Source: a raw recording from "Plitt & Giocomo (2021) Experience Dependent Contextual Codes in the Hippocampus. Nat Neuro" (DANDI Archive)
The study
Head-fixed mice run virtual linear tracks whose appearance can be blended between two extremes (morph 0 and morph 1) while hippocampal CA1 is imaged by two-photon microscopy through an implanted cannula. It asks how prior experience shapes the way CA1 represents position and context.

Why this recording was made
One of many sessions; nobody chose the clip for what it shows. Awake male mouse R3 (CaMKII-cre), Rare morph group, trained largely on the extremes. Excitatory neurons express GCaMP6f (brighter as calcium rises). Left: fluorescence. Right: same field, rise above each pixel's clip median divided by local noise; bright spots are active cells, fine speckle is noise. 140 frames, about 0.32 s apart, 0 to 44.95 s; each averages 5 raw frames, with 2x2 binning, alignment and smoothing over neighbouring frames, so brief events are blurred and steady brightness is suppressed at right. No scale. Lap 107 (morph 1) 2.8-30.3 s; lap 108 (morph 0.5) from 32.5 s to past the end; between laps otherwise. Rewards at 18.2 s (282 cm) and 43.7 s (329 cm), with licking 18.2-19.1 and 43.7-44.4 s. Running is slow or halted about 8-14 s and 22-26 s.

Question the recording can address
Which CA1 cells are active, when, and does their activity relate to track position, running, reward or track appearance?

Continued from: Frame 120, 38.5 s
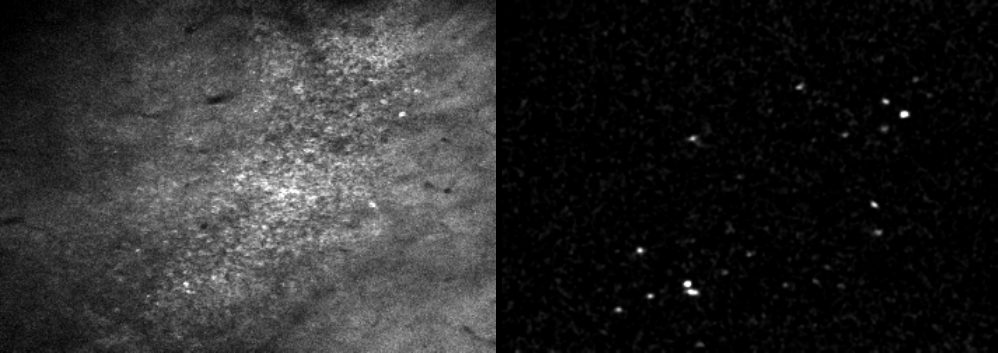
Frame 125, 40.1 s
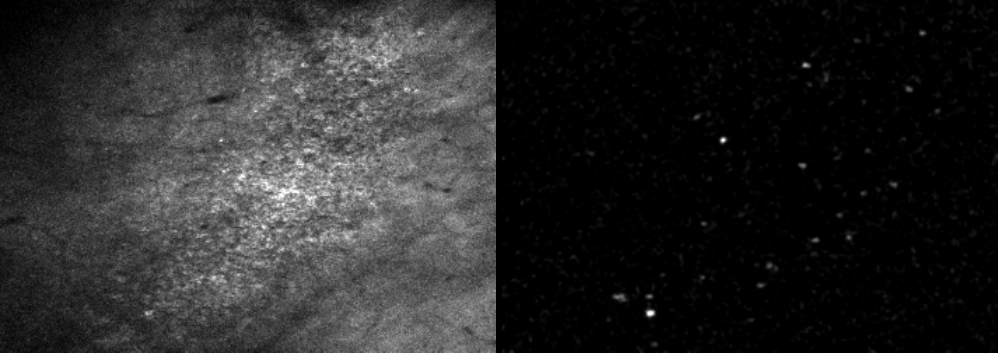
CA1 hands activity through a chain of neighbouring lower-band neurons as the mouse moves along the morph 0.5 track, while distant cells join at the same moments. The close pair stays strong to 38.8 s, weakens at 39.1 s and is gone by 39.8 s. A nearby cell, weak at 38.5 s, builds as the pair fades, leads through 39.5 s and is faint by 40.1 s, when the cell just below it, barely up at 39.8 s, becomes strong. The overlap at fixed sites shows separate neurons taking turns rather than a signal sliding with brain movement.

This local order is probably coincidental rather than a wave through the tissue: an upper-band cell peaks at 38.8 to 39.1 s, and a mid-band cell is strong from 39.8 s. Successive place fields scattered among unrelated neighbours would look like this. Reward is still over three seconds away, so its delivery cannot explain these cells, though elapsed time or approach could.

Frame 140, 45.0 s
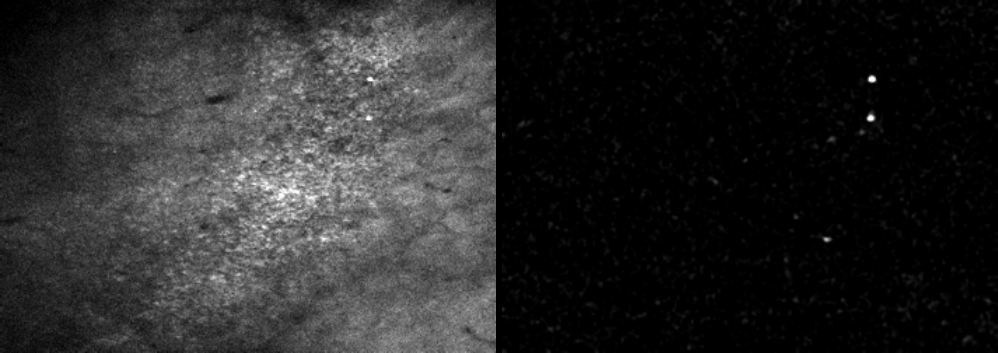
CA1 briefly activates a cluster of upper-band cells, then narrows to one persistent neuron as the mouse slows toward its second reward. The lower-band chain gives way by 40.7 s, and about seven upper-band cells are strong at 41.1 s. Two remain intense even in raw fluorescence at 41.7 s. Both have weakened by 42.7 s, when another cell just above them is strong. It stays strong through reward at 43.7 s, licking and 45.0 s, too long for one burst's calcium to clear, so it probably keeps firing. Starting about a second early, it cannot be responding to delivery; a place field near 329 cm where the mouse lingers, or reward approach, fits better.

Lap 107's reward-time neuron was mid-band, so this is a different cell, which argues against a single shared reward signal, although reward position and track appearance also changed. Nor does the code match by position here: the two upper-band neighbours that led near 330 cm on lap 107 are quiet, and this cell was silent there. A neighbour quiet at 44.0 s is strong by 45.0 s, after licking, perhaps reflecting renewed travel or reward's aftermath.

Many cells recurred early on the two laps, but those seen near the second reward did not. This could be remapping on the intermediate track, a changed reward site, slower running or lap-to-lap variability, and one lap of each cannot decide.

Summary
CA1 pyramidal cells report recent firing through GCaMP6f brightening, which outlasts the spikes by several hundred milliseconds. Throughout the clip, a few scattered neurons were active while most stayed near baseline, and the active set kept changing, as successive place fields would produce. Cells switched between laps (0-2.6 s), and strong new ones appeared as lap 107 began (2.9-3.9 s). Activity was densest while the mouse crept at 7-8 cm/s (about 9.7 s), nearly ceased at standstill (13.6 s), and returned at several of the same sites by 14.2 s. Rapid handovers followed, then a mid-band cell dominated around reward (18.1-19.1 s). The second halt also ended quietly, and only a few strong cells returned before a broad group appeared at the lap's end (30.7 s). On the morph 0.5 lap at least ten lap 107 cells fired again at similar positions (32.7-37.5 s). Later cells differed, ending with an upper-band cell active from 42.7 s through reward to 45.0 s.

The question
The movie answers this partly. Position is supported by more than order: up to about 165 cm, the active sets at matched positions on the two laps were more alike than shuffled cells (mean correlation 0.16; shuffled maximum 0.11), and position aligned them better than time since lap start (0.16 against 0.09). Beyond that, similarity vanished (-0.03). That could reflect track appearance, but reward site and speed also differed, and one lap per morph cannot show remapping. In another session of this mouse, two morph 1 laps stayed alike beyond 165 cm (0.15), while a morph 0 lap resembled morph 1 laps only before it, so sharing the start is not specific to similar tracks. Standing still was followed by quiet, but speed barely predicted the number of active cells, and the set swapped at 22.3-23.6 s while the mouse moved about 5 cm. For reward, the first dominant cell rose within about 0.3 s of delivery, so approach and response cannot be separated; the second began about a second early.

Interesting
First, the two laps share cells early and none seen near the second reward. CA1 may keep a common start-of-track code and separate later, or lap-to-lap variability may mimic this. I am confident of the early recurrence and unsure of the cause of the later difference. Many laps per morph with reward held at one position would test it.

Second, cells active at 12.0 s faded and returned at the same sites by 14.2 s. The pause may have withdrawn and then restored drive to cells with fields there. I am moderately confident; a ripple-associated burst is possible. Repeated pauses at different positions, with simultaneous field recording, would test this.

Third, a branched structure far from the cell band is strong at 16.5-17.1 s, with thin processes. It could be a displaced excitatory neuron or a dendrite. I am confident it is a real signal, but unsure of its identity. A structural z-stack and its activity across laps would help.

